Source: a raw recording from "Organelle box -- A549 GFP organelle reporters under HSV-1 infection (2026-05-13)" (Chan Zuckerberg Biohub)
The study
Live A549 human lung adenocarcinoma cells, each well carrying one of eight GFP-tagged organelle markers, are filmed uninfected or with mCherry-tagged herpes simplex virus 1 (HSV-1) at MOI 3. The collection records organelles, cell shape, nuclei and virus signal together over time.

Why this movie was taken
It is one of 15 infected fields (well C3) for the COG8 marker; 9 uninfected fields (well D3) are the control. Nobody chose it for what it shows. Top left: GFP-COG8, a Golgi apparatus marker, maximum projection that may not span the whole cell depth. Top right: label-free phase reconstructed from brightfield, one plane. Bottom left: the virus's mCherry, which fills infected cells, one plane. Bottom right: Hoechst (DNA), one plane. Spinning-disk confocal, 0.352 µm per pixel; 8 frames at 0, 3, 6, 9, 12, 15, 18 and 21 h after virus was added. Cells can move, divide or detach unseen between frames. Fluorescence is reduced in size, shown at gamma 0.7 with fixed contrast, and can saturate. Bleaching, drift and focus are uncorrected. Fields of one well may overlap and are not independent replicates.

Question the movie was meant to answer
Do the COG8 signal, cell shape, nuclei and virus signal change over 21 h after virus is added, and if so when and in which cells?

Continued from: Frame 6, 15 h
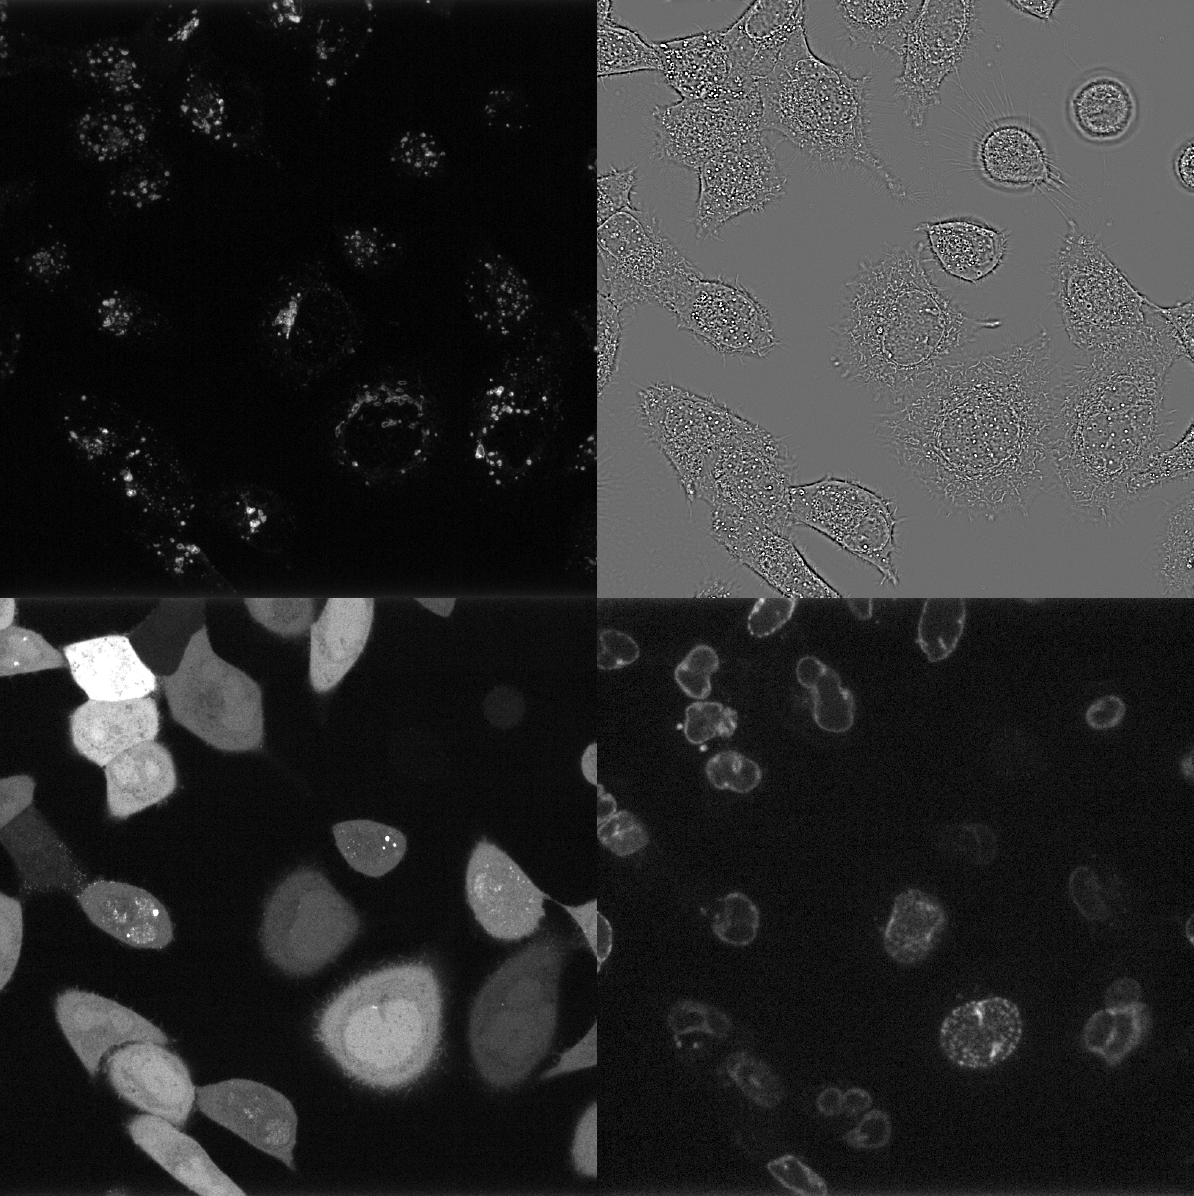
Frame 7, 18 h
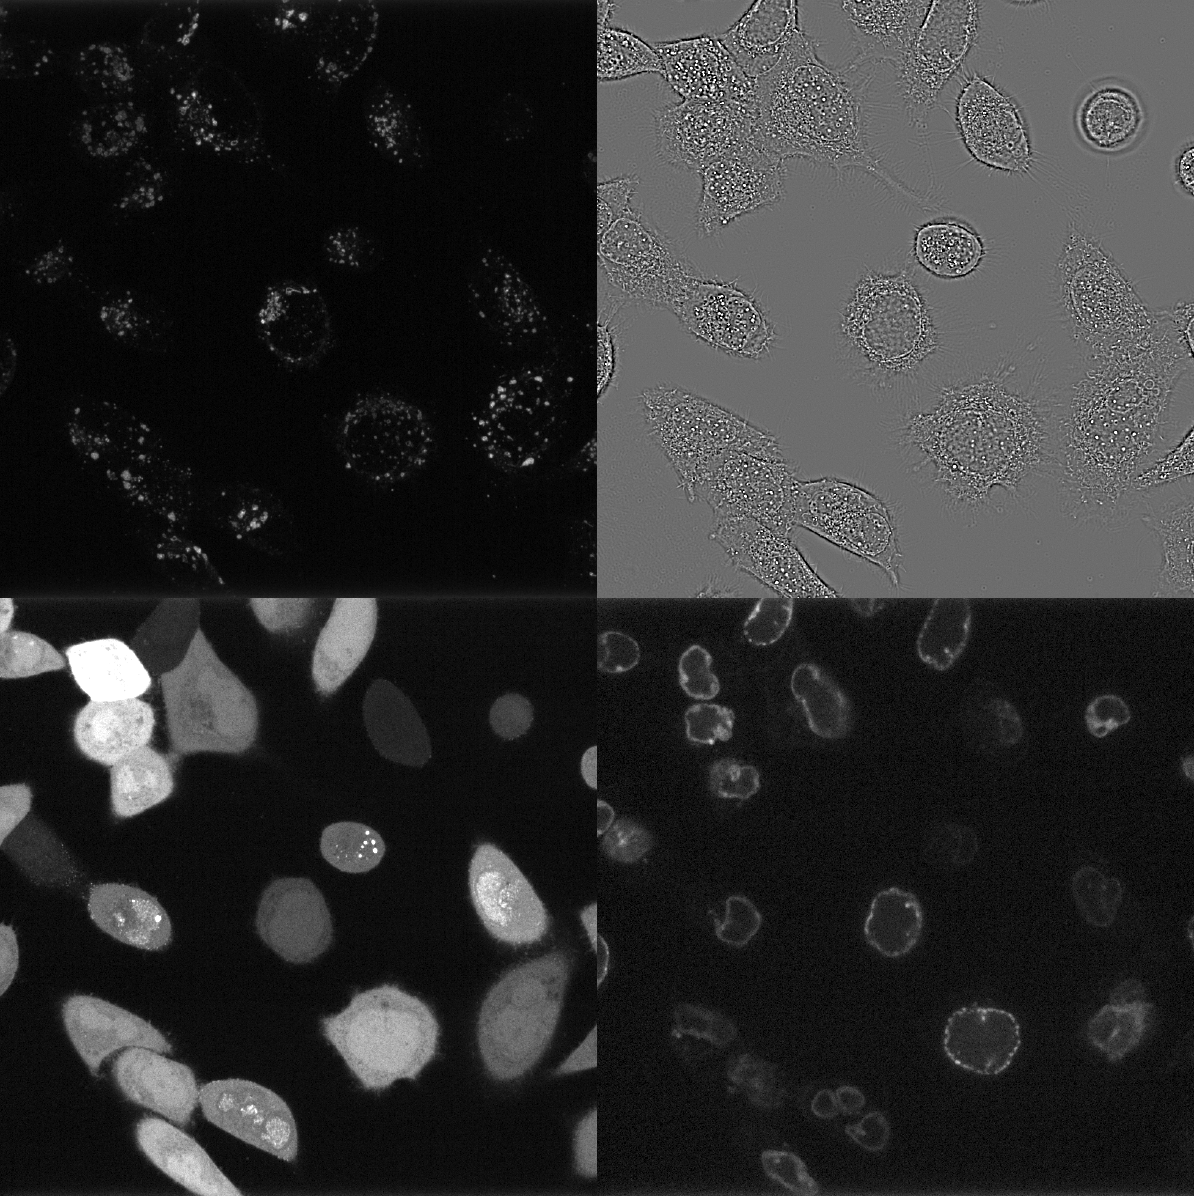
Viral gene expression has now reached the last upper-right holdouts, while the Golgi opens in the central cell, which had held a single cluster longest. That cell has retracted, leaving fine fibres, and its COG8 has opened into a partial ring around a nucleus whose DNA now lines the rim sharply, although its mCherry has barely risen since 15 h. Golgi breakup therefore does not simply follow reporter level. The teardrop cell, already well advanced, has gone from a broken COG8 ring to small scattered puncta.

The teardrop cell has also retracted, and its DNA is again a beaded rim around an mCherry-filled interior. The granular DNA at 15 h therefore probably reflected a focal plane near the surface of a flatter nucleus.

mCherry granules have multiplied, and in the post-mitotic cell they pack two of the separate nuclear lobes, with another clump in the gap between lobes. This strengthens the case for nuclear assemblies, possibly within replication compartments, without explaining every granule.

One holdout has respread and turned dimly positive; its rounded neighbour has brightened as its COG8 nearly vanished, by loss, dispersal or defocus.

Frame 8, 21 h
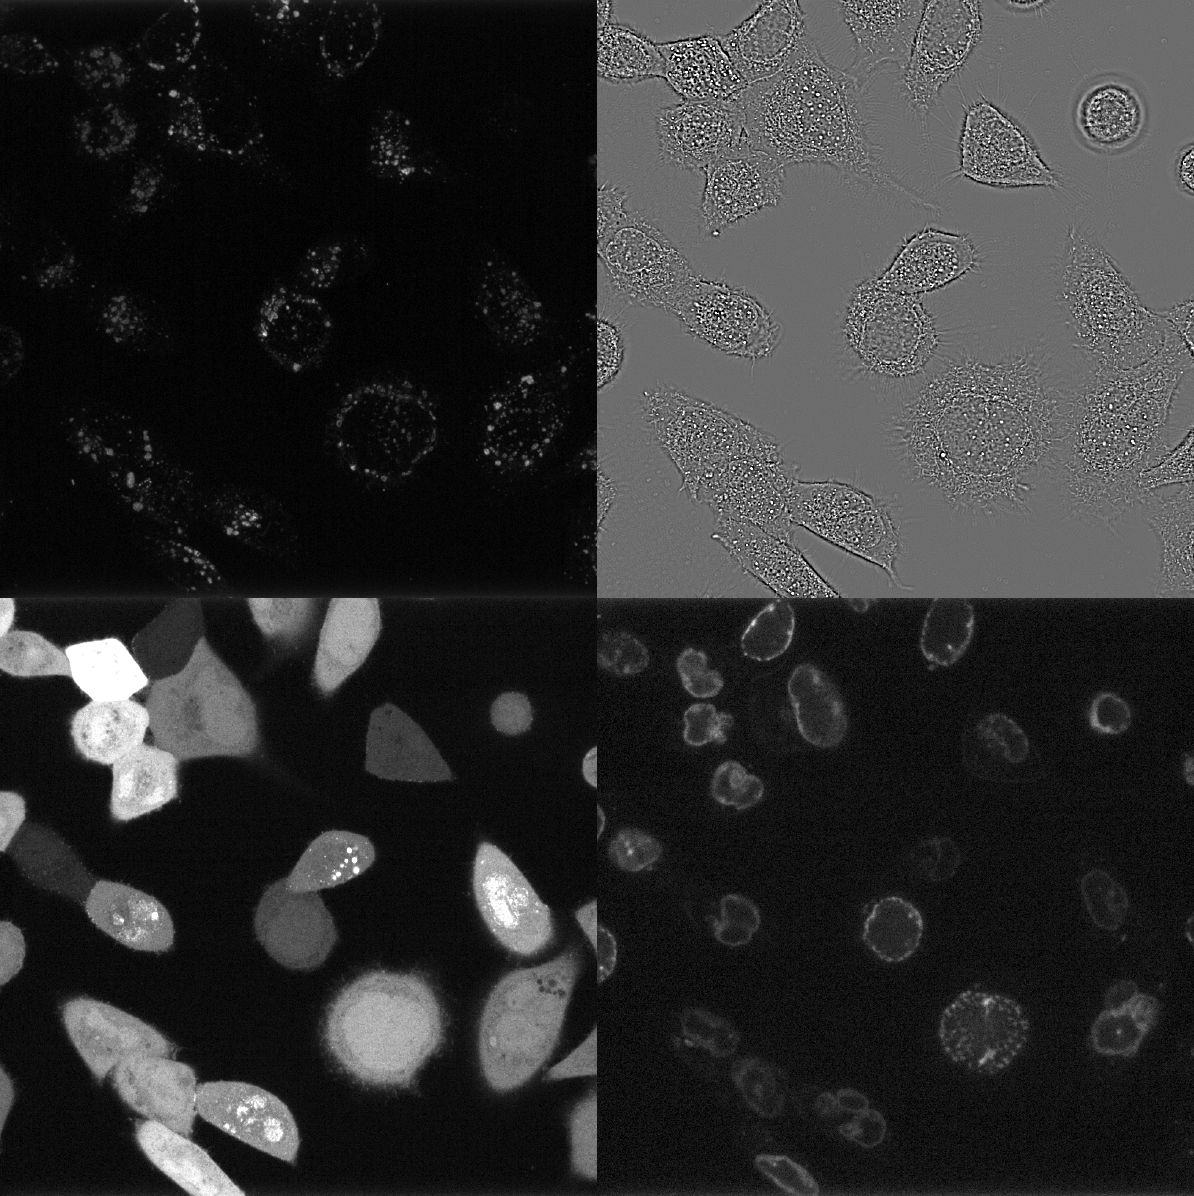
Infection has reached a late stage across the field without visible lysis: the cells followed here remain present, most attached, and none has rebuilt a compact Golgi. In the central cell, COG8 now nearly encircles a rounder nucleus with a sharp DNA rim, yet mCherry stays low, so reporter level is a poor measure of how far a cell has changed. The former upper-right holdout is brighter and has reshaped into a triangle, while its neighbour stays round, with COG8 barely detectable.

The teardrop cell has spread again and its nuclear outline has grown by about a quarter, through flattening, expanding replication compartments or both. COG8 puncta lie mostly at its edge, and DNA dots again cover its face.

mCherry granules are brighter in the right-hand cell's nuclear region, but fine specks still lie in its cytoplasm and in the small cell's, so nuclear assemblies cannot explain all of them. Below that right-hand cell, mCherry-excluding vacuoles that were faint at 18 h have become distinct in a large cell, possibly swollen endosomes or another stressed compartment. Three uninfected fields still have compact perinuclear COG8 and a nearly closed cell layer at 21 h, which favours virus as the cause, although they come from another well.

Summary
COG helps maintain the Golgi by tethering recycling vesicles, while microtubules normally gather its stacks near the centrosome. At 0 h, most cells kept COG8 in compact clusters or crescents beside the nucleus; only the mitotic-looking cell had it scattered. By 6 h, many cells had retracted, and viral mCherry was clear in seven. Some Golgi had broken into puncta or ring-like bodies, and host DNA lined the rims of several nuclei, as expected if viral replication compartments displace chromatin (PMC6832731).

By 9 h most cells expressed mCherry. Golgi breakup then progressed at different speeds: the teardrop cell's COG8 spread steadily until it ringed the nucleus by 15 h, whereas the central cell held one cluster to 15 h and opened it by 18 h. The last holdouts became positive at 15 to 18 h. At 21 h, COG8 was dimmer and dispersed, often around nuclei, and the teardrop cell's nucleus had enlarged. Several cells had respread, and I saw no obvious lysis. Infection therefore seems to reorganise the Golgi and nucleus well before it destroys the cell.

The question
Largely yes. All four readouts change. mCherry is absent at 0 and 3 h, clear in seven cells at 6 h, in most by 9 h, and in the last holdouts by 18 h; in another field of the well one cell is faintly positive at 3 h. COG8 opens from 6 h in early cells and disperses in nearly all by 21 h. Chromatin rims appear from 6 h. Retraction starts by 3 h, is widespread at 6 h and often reverses. The 0, 6, 12 and 21 h frames show this best.

The controls support a viral cause. In three infected fields the mean COG8 fragment shrank from 15-22 to about 5 µm²; in three uninfected fields it stayed near 18-26 µm². Uninfected cells closed the gaps and multiplied without widespread retraction or mCherry; the infected fields did not fill in. COG8 signal fell by about two thirds across infected fields but stayed within about a quarter in controls. However, signal per nucleus also fell in controls, so dilution by division or bleaching may add to the dimming. Exact order remains unresolved: sampling is every 3 h, the reporter lags, each condition is one well, and defocus can lower signal.

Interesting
1. *Reporter level and damage separate.* The central cell stays dim yet has dispersed COG8 and a sharp DNA rim at 21 h. It may carry few expressing genomes, or shut down protein synthesis. The mismatch is clear, its cause unknown. Stain ICP4, ICP8 and a late glycoprotein, and count viral genomes.

2. *Golgi breakup starts at a different time in each cell, and sometimes ends as a perinuclear ring.* In infected fibroblasts the Golgi compacts, then fragments as the centrosome is lost (PMC7948757), so microtubules may stop gathering it, or be anchored around the nucleus instead. I am fairly sure of the sequence in two cells, unsure of the mechanism. Image tubulin and γ-tubulin faster, with GM130 and TGN46 to separate Golgi breakup from COG8 redistribution.

3. *mCherry granules form in some cells only.* In the oval cell nearly all overlie the nucleus (21 of 22 at 12 h), and in the post-mitotic cell they pack separate lobes, but some lie outside, especially in the small round cell. They could be nuclear assemblies, protein aggregates or lysosomes. Their growth is clear, their depth uncertain. Use z-stacks with ICP8, lamin and LAMP1, and express mCherry without virus.

